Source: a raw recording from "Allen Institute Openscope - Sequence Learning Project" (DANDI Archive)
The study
Head-fixed mice on a running wheel passively watch three 2 s natural movie clips (A, B, C) while two-photon microscopy images several visual cortical areas. The study asks whether cortical neurons come to predict a learned sequence.

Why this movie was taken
One of many recordings, not chosen for what it shows; it may be uneventful. Awake male mouse 695164 (Cux2-CreERT2;Camk2a-tTA;Ai93), two earlier training sessions; 66 min into a training session, in the random-order block after 500 A-B-C repeats. Single plane, posteromedial visual cortex (PM), 233 µm deep. GCaMP6f in upper-layer excitatory neurons brightens when a cell fires. Left: fluorescence. Right: same field, dF/F against each pixel's clip median, black 0% to white +84%. Flickering speckle is noise. 1.21 µm per pixel; 142 frames, 0-59.32 s, about 0.42 s apart, each averaging 4 raw frames, so fast events are blurred. Motion-corrected, smoothed. Onsets (s): A 2.8, 6.8, 10.8, 14.8, 34.9, 36.9, 50.9; B 20.8, 24.9, 26.9, 30.9; C 16.8, 18.8, 32.9, 40.9, 42.9, 44.9, 48.9, 52.9; grey 0.8, 4.8, 8.8, 12.8, 22.9, 28.9, 38.9, 46.9, 54.9, 56.9, 58.9; A is on at 0 s. Running (cm/s): 34-42 until 27 s, 18-23 to 33 s, 6 to 36 s, 27 to 39 s, then 47-63.

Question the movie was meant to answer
Which cells, if any, change brightness, when, and is there any relation to the clips, grey screen or running?

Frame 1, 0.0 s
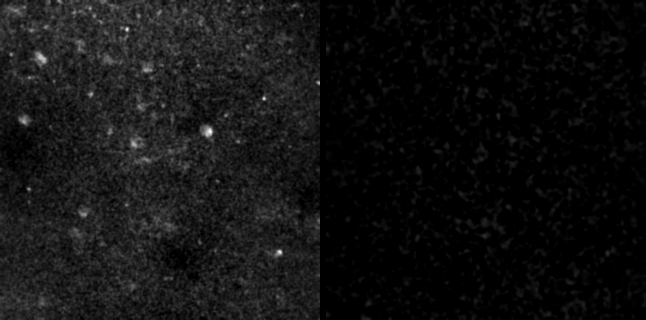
The excitatory neurons here lie 233 µm down in PM, a higher visual area that in mice receives input from V1 and thalamus along with locomotion and arousal signals. When one of these cells fires, calcium enters through voltage-gated channels, binds GCaMP6f and raises its fluorescence; the signal then decays over some hundreds of milliseconds, so brightness is a smoothed trace of spiking. Only about ten cell bodies stand out from a dim haze of out-of-focus dendrites and axons, with small puncta that are probably neurites cut in cross-section and a faint thin process running between the central cells. The dark patches are probably blood vessels or their shadows. Cells that stay silent may simply be too dim to see.

After 500 ordered A-B-C repeats, clips now come in random order, so a cell could respond to a clip's content, to an unexpected transition, to grey onset, or to running.

At this moment clip A is on and the mouse is running fast, yet no cell rises above its own median: dF/F shows only noise-like speckle, with no soma-shaped signal. The brightest somata, including the one just above centre, therefore reflect resting fluorescence, probably high indicator expression or resting calcium, rather than a burst of firing now.

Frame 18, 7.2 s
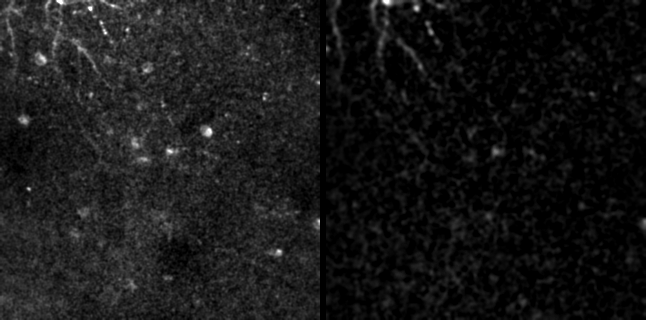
Several neurons fire in this interval, at different times. A small cell between the central somata, barely visible at rest, ramps up through grey: it is up by 1.3 s, about half a second into grey, climbs frame by frame and is brightest at 2.5-2.9 s, as A begins. Its signal has mostly cleared by 3.4 s and is gone by 4.2 s. It ramps again, more weakly, from 5.5-5.9 s in the next grey, is highest at 6.3-6.7 s and is falling at 7.2 s, just after A begins. A gradual climb suggests accumulating spikes rather than one burst at clip offset; two grey periods hint at a grey response, or chance.

A second neuron, apparently centred at the upper-left edge, starts brightening there by 5.5 s, before A's onset at 6.8 s, so A did not start it. By 7.2 s its branches are traced outward, probably because back-propagating spikes open calcium channels along the dendrites; the beaded process nearby, up since 5.5 s, may be axon. A cell at the right edge is also up, as it was briefly at 2.9 s.

The neuropil haze lower in the field rises at 3.4 and 7.2 s, soon after A onsets, a likely visual response. A soma below and left of the central cells brightens at 3.4 s, 0.6 s into A. Running stayed fast throughout.

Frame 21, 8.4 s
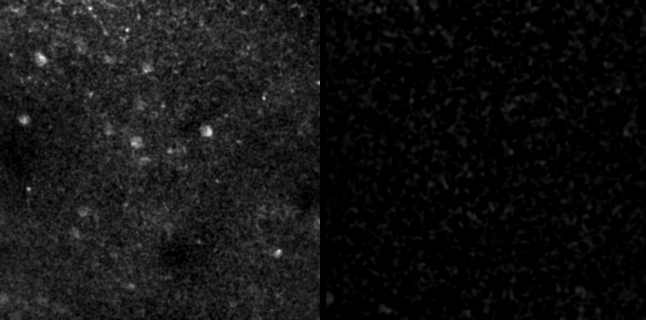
The active neurons fall quiet while clip A is still playing and the mouse still runs fast, so neither the clip nor running sustains their firing. The upper-left neuron apparently stops spiking near 7.2 s: its branches are faint by 7.6 s and back in the noise by 8.0 s, about as fast as pumps clear calcium and GCaMP6f releases it. The beaded process does not fall at all by 7.6 s, is about half as bright at 8.0 s and leaves a trace at 8.4 s. Thin dendrites probably clear faster because they have more membrane per volume, though the beaded process may belong to another cell.

The central and right-edge cells have also dropped by 7.6 s. The soma below and left of the central cells that brightened 0.6 s into the previous A rises again at 7.6 s, 0.8 s into this one, and is gone by 8.0 s. Two brief rises at a similar delay make an A response possible, though both are dim. The neuropil haze also subsides. By 8.4 s no cell body stands clearly above its median; the resting-bright somata stay unchanged.

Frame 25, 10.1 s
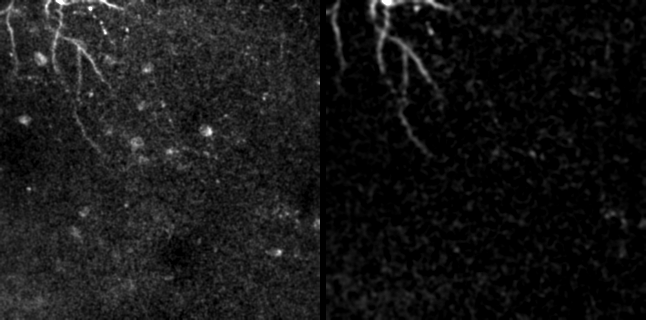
The upper-left neuron fires again during grey. Its branches are silent at 9.7 s and filled by 10.1 s, about 1 s after grey onset and before A at 10.8 s. The rise within one frame fits a burst of back-propagating spikes reaching the whole visible arbor almost at once. The beaded process lights with it again, so it is more likely this cell's axon. The first episode also began about 1 s into grey, which could reflect a delayed offset response or anticipation of the next clip, but two events could still be spontaneous.

A different neuron, upper centre, brightens at 8.8 s with short flanking processes, stays up at 9.3 s and is nearly gone by 9.7 s. A dimmer neighbour to its left follows a similar course. Their rise coincides with A ending, but frame averaging cannot separate late A from grey onset.

The small central cell rises only faintly. The lower haze also rises slightly at 10.1 s, before A, weakening the earlier clip-onset reading. Running remains fast throughout.

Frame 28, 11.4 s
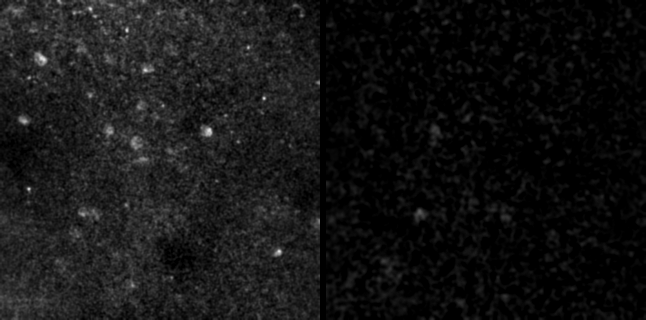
The upper-left neuron's burst ends during grey. Its branches fall from fully filled at 10.1 s to barely detectable at 10.5 s, before clip A starts at 10.8 s, which points to a brief volley rather than sustained firing. A's onset did not end it, and A does not restart it by 11.4 s. The first episode outlasted A's onset, so the two are not tightly locked to the coming clip, which weakens the anticipation idea. The beaded process again clears last, with a trace at 10.9 s.

The right-edge cell is clearer at 10.5 s, remains up at 10.9 s and is gone by 11.4 s, so its rise also began in grey.

About 0.6 s into A, a dim soma appears in the lower left. It is a different cell from the one that rose 0.6-0.8 s into the two earlier A clips, lying some 45 µm farther from the central cells. That earlier cell shows no clear signal now, which weakens the case that A drives it. A soma just left of the central cells brightens weakly. Running stays fast throughout.

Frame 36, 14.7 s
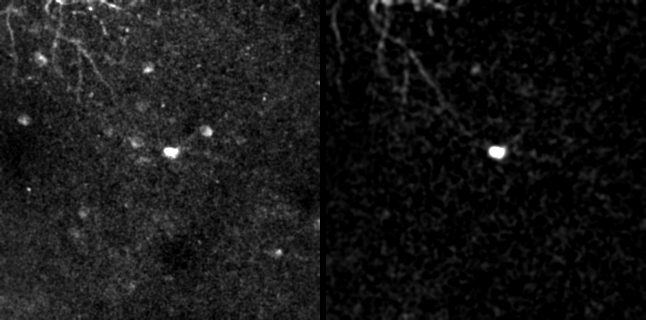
Several neurons fire in turn around one grey period. An upper-left soma with a short process brightens at 12.2 s, late in A. The upper-centre cell starts faintly at 12.6 s, peaks at 13.0 s with its proximal processes filled, and has mostly decayed by 13.5 s. It also rose as the previous A ended, so an offset response is more plausible, although late-A drive remains possible.

The small central cell then climbs steadily, weak at 13.5 s, stronger at 13.9 s and saturated at 14.3 and 14.7 s, repeating the gradual ramp of the first grey period. It has now risen in four consecutive grey periods, once only faintly, which argues against purely spontaneous firing. It could be grey-driven, disinhibited when the movie stops, or anticipating the next clip.

The upper-left arbor, silent at 14.3 s, fills by 14.7 s, its third grey period running but later than before; frame averaging leaves the exact order against A's onset tight. A long branch ends near the central cell but was dark while that soma was already bright, so it probably belongs to the upper-left neuron.

The dim lower-left soma of early A was gone by 11.8 s. Running stays fast.

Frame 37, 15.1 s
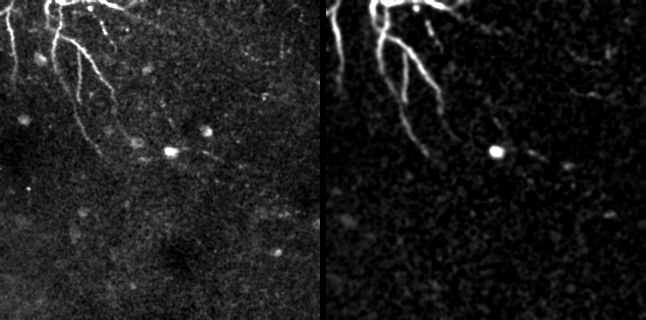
The upper-left neuron is now firing hard: its arbor goes from faint at 14.7 s to several strongly filled branches at 15.1 s, about 0.3 s into clip A. Because calcium was already rising around A's onset and one spike rarely fills thin branches this strongly, this is probably a continuing burst that began in late grey, though A could be adding drive. In two earlier episodes A's onset neither started nor restarted it.

The branches thin and fade away from the edge, as expected if spikes spread outward from a soma beyond it. One long branch is now bright, while the far end of the one that pointed to the central cell fades although its trunk brightens. The field has not moved sideways, so this is either uneven calcium between branches or a very slight focal change. Scattered fragments near and right of the central cells light with the arbor, as they did weakly in both earlier episodes, so they are probably neurites of this cell or of one firing with it.

The small central cell stays saturated, so its grey-period firing has carried over into A, or its calcium has not yet cleared. The neuropil haze rises again early in A. The remaining trace in the upper-centre cell is gone.

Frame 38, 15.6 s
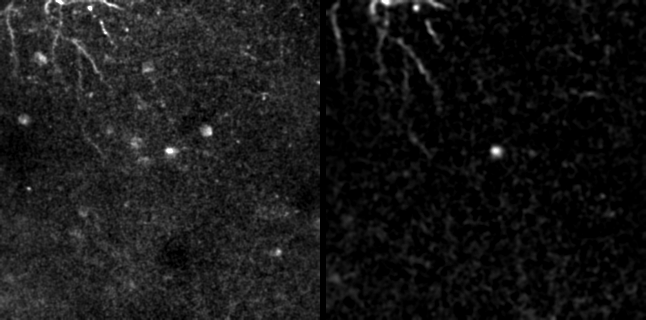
The upper-left neuron's burst ends while clip A is still playing. Its branches drop from strongly filled at 15.1 s to faint, broken traces at 15.6 s, about 0.8 s into A, so spiking has probably stopped or slowed sharply and calcium is being cleared. This repeats the first episode, which also ran past A's onset and then collapsed, so A does not sustain this cell. The trunks near the edge and the beaded process again stay brighter than the thin branches.

The small central cell is also falling, though its soma remains well above its median. After more than a second of strong signal, this slower decline could be clearance of a large calcium load or weaker continued spiking.

The fragments near and just right of the central cells fade by about as large a fraction as the arbor, although the central soma is still bright, which again ties them to the arbor's activity. The soma that brightened early in the first two A clips is at most faint here, weakening an A response. Running remains fast, so it does not explain the decline.

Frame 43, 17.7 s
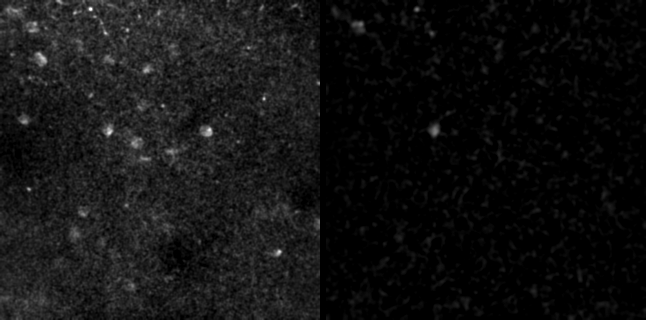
The population hands over from grey-linked cells to others as clip A gives way directly to clip C at 16.8 s. The upper-left arbor and most of the small central cell's signal are gone by 16.0 s, so that cell's firing had probably stopped and its slow decline was mostly clearance. The branches do not refill and the central cell does not restart at the A-to-C change, which fits a role for grey, though one transition is little evidence. The beaded process holds a plateau from 16.0 to 17.7 s instead of decaying, and the spot at the edge rises weakly at 16.8-17.2 s. The upper-left neuron may therefore be firing a few spikes, too weakly to fill its branches, if both structures are its own.

An upper-centre soma rises at 16.4 s and is gone by 17.2 s. It is not the cell that fired around earlier A endings but a neighbour nearer the edge, which also rose at 0.4-0.8 s, as an earlier A ended. Both rises began before A was over, favouring late-A drive over an offset response.

A neuron left of the central cells brightens at 17.2 s, about 0.4 s into C, and holds at 17.7 s, when another upper-left soma appears. The first also rose weakly 0.6 s into an A clip, so it is not exclusive to C. The unexpected transition could also contribute; running stays fast.

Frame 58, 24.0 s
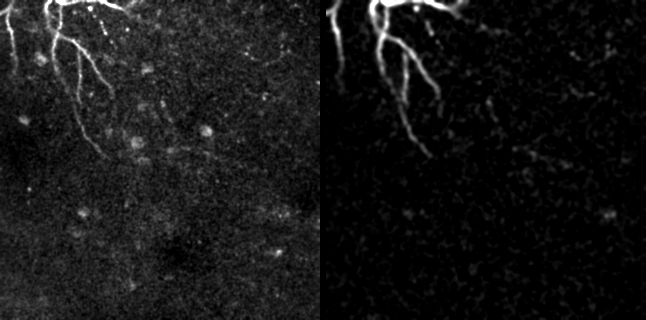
The upper-left neuron fires again in grey, after its arbor stayed dark through the two C clips and B. Its branches are dark at 22.7 s, late in B, faint by 23.6 s and strongly filled by 24.0 s, about 1.1 s into grey and before the next clip. Earlier grey periods followed A; this one follows B, so grey or clip offset now explains its firing better than A's content. Anticipation of A specifically is less likely, though order here is random. Fragments right of the central cells light again with the arbor while the central soma is silent, so they may be its distal neurites.

A lower-left neuron bursts abruptly at 20.2 s, about 1.4 s into the second C and 0.6 s before B, so B did not start it. Its soma saturates with several dendrites filled, as expected from a strong volley of back-propagating spikes, stays saturated to 21.0 s and decays through B. It also rose weakly 1.3 s into the previous C, so late-C drive is possible. Its neighbour peaks at 22.3 s, late in B, and a soma near the bottom follows at 22.7 s.

The neuron active early in the first C has faded by 18.5 s and shows no clear signal at 19.8 s, weakening a C response. Running stays fast.

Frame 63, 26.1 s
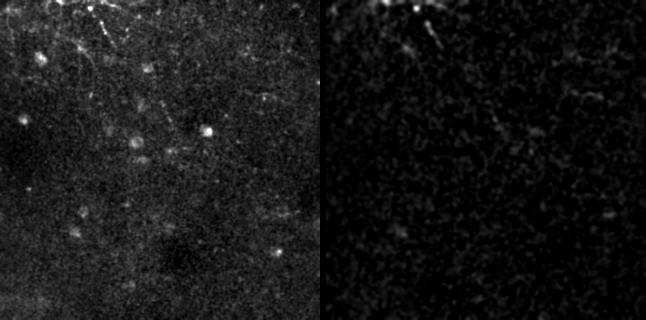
The two grey-linked neurons fire together across the change from grey to clip B. The upper-left arbor stays strongly filled from 24.0 to 25.2 s, so its spiking probably continued past B's onset at 24.9 s. It weakens by 25.7 s and is nearly gone by 26.1 s, while the beaded process again lasts longer. Similar run-ons followed A's onset, so the carry-over is not specific to A; B may suppress the firing, or the burst may simply end.

The small central cell, faint at 24.4 s, peaks at 24.8 s, late in grey, and has largely cleared by 25.7 s. It too now fires after B, which weakens a link to A's content; its late rise fits slow build-up in grey, or anticipation, better than a fast offset response. The process to its right appears to join this soma at 24.8 s, but it was already lit at 24.0 s while the soma was silent and still bright at 25.7 s after the soma had dimmed, so it goes with the arbor rather than this cell.

The resting-bright soma just above and right of it brightens at 25.7 s, about 0.8 s into B, then fades by 26.1 s, possibly a B response. A resting-bright lower-right soma also rises weakly at 24.4-25.2 s. Running stays fast.

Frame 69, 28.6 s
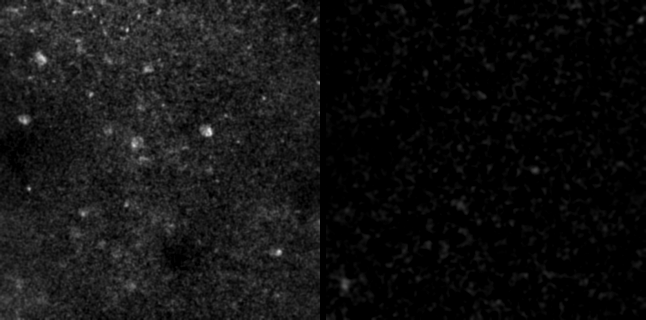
The grey-linked cells stay off as one B clip runs straight into another at 26.9 s. The upper-left arbor is dark by 26.5 s and its beaded process is almost gone by 26.9 s, with no restart, as expected if their firing needs grey.

Other neurons take over. One near the right edge rises faintly at 26.5 s, is clear by 26.9 s, strongest at 27.3-27.8 s and gone by 28.6 s, which suggests about a second of spiking and then clearance. Its rise began before both the second B and the drop in running at about 27 s, so neither started it, though either could have shaped the peak. A weaker cell below the resting-bright soma is clearest at 27.8 s and fading by 28.6 s.

The resting-bright soma rises slightly at 27.3 s, about 0.4 s into B, weakly supporting a B response. A lower-left soma brightens at 26.5 s, late in B, probably one of the pair active around the previous B. Another soma appears lower left at 28.2-28.6 s.

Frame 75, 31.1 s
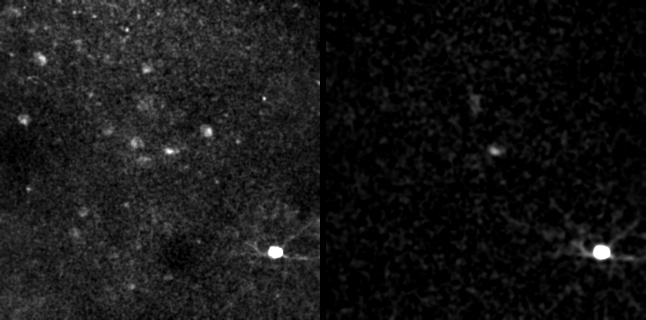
A resting-bright neuron at lower right launches one of the strongest bursts so far across the change from grey to clip B. Its soma brightens at 30.7 s, just before B's nominal onset at 30.9 s, and saturates by 31.1 s with several dendrites filled around it. This fits a rapid spike burst whose back-propagation opens calcium channels in the proximal dendrites. Frame averaging leaves the order against B tight, so a start in late grey is likely but not certain. The same soma rose weakly from 24.4 s, late in the previous grey before a B clip, so late grey may favour it, but it was silent late in the earlier grey periods before A.

The small central cell is at most faint at 29.9 and 30.7 s, then clear at 31.1 s, again late in the grey-to-clip sequence. The upper-left arbor, however, does not fill during this grey period, so grey is not sufficient to drive it. Slower running, now about 20 cm/s, could have reduced its drive, but one failure could also be chance.

The neuropil haze rises with B's onset, as it did after most grey-to-clip changes. A soma toward the right edge, the one active around the previous B onset, rises briefly at 29.4 s.

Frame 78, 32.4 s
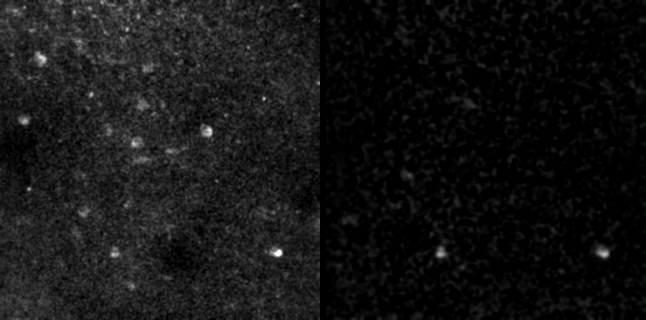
The lower-right neuron's burst winds down while clip B is still playing, so B does not sustain it. Its dendrites thin by 31.6 s and are lost in the noise by 32.0 s. The soma stays saturated until then and falls sharply only by 32.4 s, as expected if thin branches clear calcium faster than a heavily loaded cell body. Spiking therefore probably stopped or slowed soon after 31.1 s. The small central cell is also off by 31.6 s, once more ending shortly after a clip begins.

The resting-bright soma right of centre brightens weakly at 31.6 s, 0.7 s into B. It has now risen 0.4-0.8 s into three of four B clips, which makes a B response more plausible, though this rise is dim and confined to one frame.

A soma low in the field flickers at 31.6 s, dims at 32.0 s and is clear at 32.4 s, about 1.5 s into B. It lies some 50-55 µm from the pair of lower-left neurons that were active around earlier clips, so it is a different cell and gives no repeat of their timing. The soma below and left of the central cells, seen early in the first two A clips, also rises at 32.0-32.4 s, so it is not exclusive to A. Running is steady and slower, so it does not obviously time these changes.

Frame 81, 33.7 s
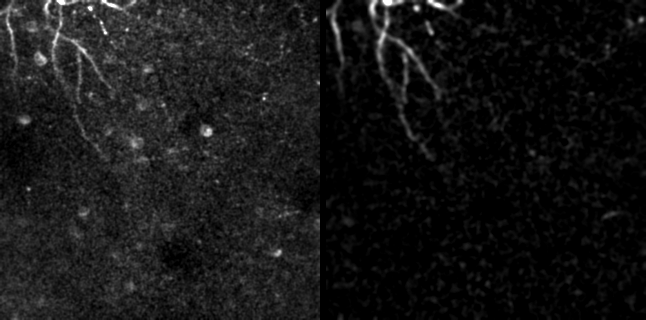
The upper-left neuron now fires strongly in the middle of a movie clip, so grey is not necessary for its activity, as I had proposed. Its branches show nothing above noise at 33.2 s and are filled by 33.7 s, about 0.8 s into C, which followed B with no grey between. The whole visible arbor rising within one frame again fits a spike burst back-propagating from a soma at or beyond the edge. The two earlier C clips did not visibly fill it, so C's content alone is an unlikely trigger. The B-to-C transition or the drop in running to about 6 cm/s at 33 s could contribute, but spontaneous bursting also remains possible.

The fragments near and right of the central cells light weakly with the arbor while the small central soma stays dark, so they belong with this neuron's activity rather than with that cell. The lower-right soma has nearly cleared by 32.8 s. The soma active low in the field is gone then too, around C's onset, so its burst was brief.

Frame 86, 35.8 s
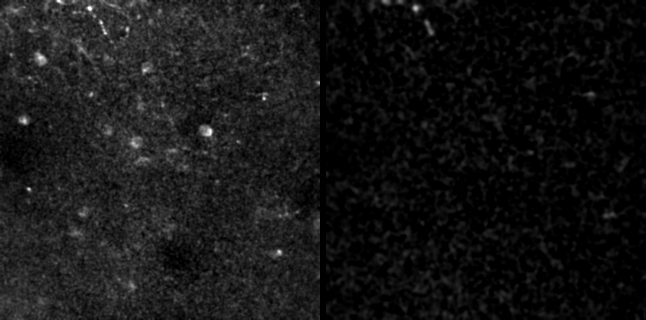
The upper-left neuron sustains its burst through the rest of clip C, then falls silent soon after A follows at 34.9 s. Its arbor is brighter at 34.1 s than at 33.7 s and stays strongly filled until 34.9 s, so it probably kept spiking for about a second, since one brief volley would have cleared sooner. The branches weaken by 35.3 s and are nearly in the noise by 35.8 s. Earlier bursts also collapsed within a second or so of A or B onset. Clip onsets may therefore suppress this cell, but one burst ended in grey. It goes quiet while running is still about 6 cm/s, so slow running alone does not sustain it.

Fine processes right of the central cells and toward the right edge stay lit with the arbor and fade with it, while the small central cell shows no clear signal. They have followed this arbor in every episode, so they are probably this neuron's axon collaterals or distal dendrites, or neurites of a co-active cell. The beaded process again clears last.

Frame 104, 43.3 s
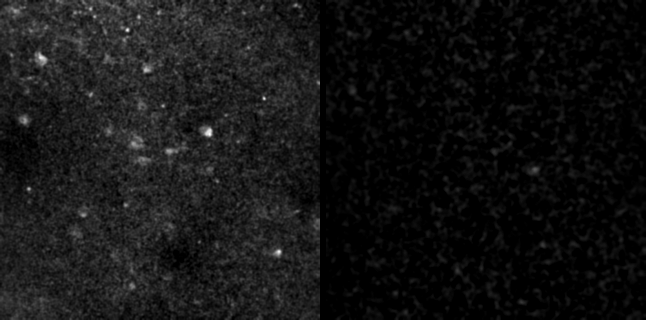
The grey-linked pair stays silent as the mouse speeds up from about 6 to above 50 cm/s, so fast running alone does not drive these neurons. In the grey period from 38.9 s the upper-left arbor never rises and the small central cell shows at most a trace, although it usually ramps up in grey. This second consecutive grey period without the arbor weakens both its link to grey and my idea that slow running had prevented the earlier response. The beaded process alone lights dimly from 39.5 to 41.6 s, so it can be active when the branches are not.

Other cells take brief turns. A resting-bright central soma peaks at 36.2 s, 1.3 s into A, and rises again more weakly at 37.9-38.3 s, 1.0-1.4 s into the next A. A soma in the upper-left corner is brightest at 36.6 s, before the second A, so that clip did not start it. The upper-centre neuron rises at 37.9 and 38.7 s, within A, and again early in C at 41.2-41.6 s, so it is not confined to A endings. A soma low in the field with a short process bursts at 38.7 s, just before grey.

A dim soma below the resting-bright cell right of centre rises 0.3-0.4 s into both C clips, at 41.2 and 43.3 s, as it did early in two earlier C clips. That hints at a C response, although it was also active during the second B.

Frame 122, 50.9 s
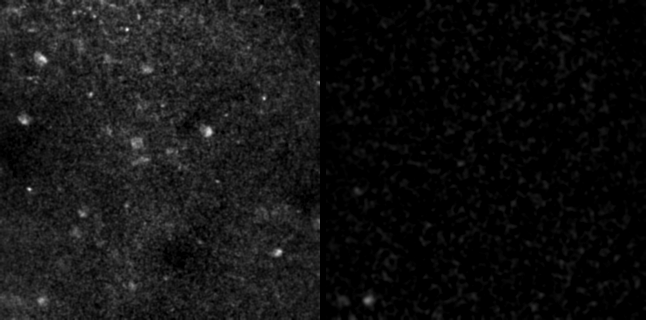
The small central cell ramps up again in grey after a quiet stretch through three C clips. It is barely above noise at 47.1 s, 0.2 s into grey, clear by 47.5 s, and climbs steadily to its peak at 48.8 s, just before C begins. By 49.6 s, 0.7 s into C, only weak calcium remains and by 50.1 s none. The gradual rise looks like accumulating spikes rather than one burst. It has now fired in grey before A, B and C and after more than one clip, so slow build-up or disinhibition in grey explains it better than clip content, though it does not rise in every grey period.

The upper-left arbor stays dark through this grey and at 49.2 s, is filled at 49.6 s, 0.7 s into C, and is gone by 50.5 s. Its burst therefore began after C did, its second start inside a C clip and a third grey period in a row without it. The same branches reappear during fast running, so simple suppression by speed is unlikely to explain its earlier silence.

A soma near the bottom-left corner, beside a dimmer neighbour, is brightest at 50.5 s, 1.6 s into C, and already fading at 50.9 s as A begins. A therefore did not start it, leaving late C or spontaneous firing.

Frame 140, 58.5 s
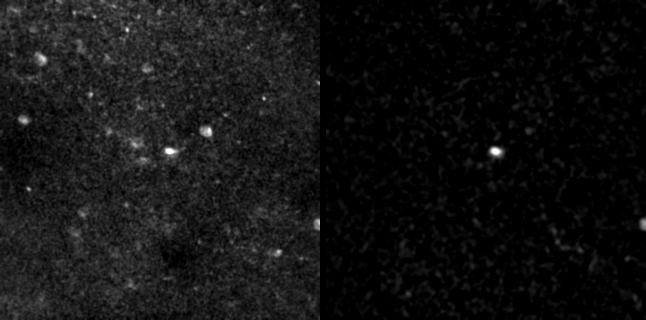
The small central neuron gives the clearest evidence yet of grey-linked firing, because the screen now stays grey from 54.9 s. It is silent at 54.7 s, rises by 55.5 s and stays active to 58.5 s, well beyond the usual 2 s grey period. Its signal climbs in steps, with dips at 56.4 and 57.2 s that never reach baseline and a peak at 58.1 s, so it probably fires repeated bursts as excitation builds or clip-driven inhibition is lifted. After each earlier clip onset its signal fell to baseline within about a second and a half, which looks like suppression by clips; anticipation at a fixed time fits less well. In other mice, PM neurons inhibited by visual stimuli likewise ramp up while the screen is grey, even in animals never trained on the timing (PMC13496207).

A right-edge neuron joins by 56.8 s, and a thin process in the lower right lights at 57.2-58.1 s. The upper-left arbor stays dark throughout, further weakening its grey link.

The upper-centre neuron rises from 53.0 s and peaks at 53.8 s, 0.9 s into C, again after an A ending, though it has also fired within clips. The bottom-left soma that rose late in the previous C rises again at 54.3-54.7 s, late in C. It was silent in the six earlier C clips, so a late-C response remains a weak hint. Running stays fast.

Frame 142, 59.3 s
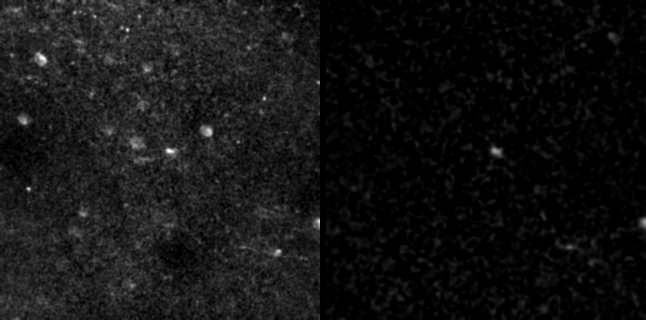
The small central neuron's signal weakens while the screen is still grey, so its firing can decline without a clip to suppress it. Its soma drops to about half between 58.5 and 58.9 s, then barely falls further by 59.3 s. The first step is probably calcium clearance after intense spiking; the plateau that follows suggests continued weaker firing. Two earlier dips in this long grey also stopped well above baseline and were followed by new rises, whereas after clip onsets the signal went all the way down. Suppression by clips therefore remains plausible, with prolonged grey favouring repeated bursts rather than steady firing. Spike adaptation or fluctuating input could produce the dips.

The right-edge neuron stays active, so the two cells do not switch off together. The thin process near the lower-right resting-bright soma, lit since 57.2 s, brightens again at 58.9 s and shortens to one segment by 59.3 s, but that soma does not rise, leaving the process's owner uncertain. The upper-left arbor stays dark, and running is still fast.

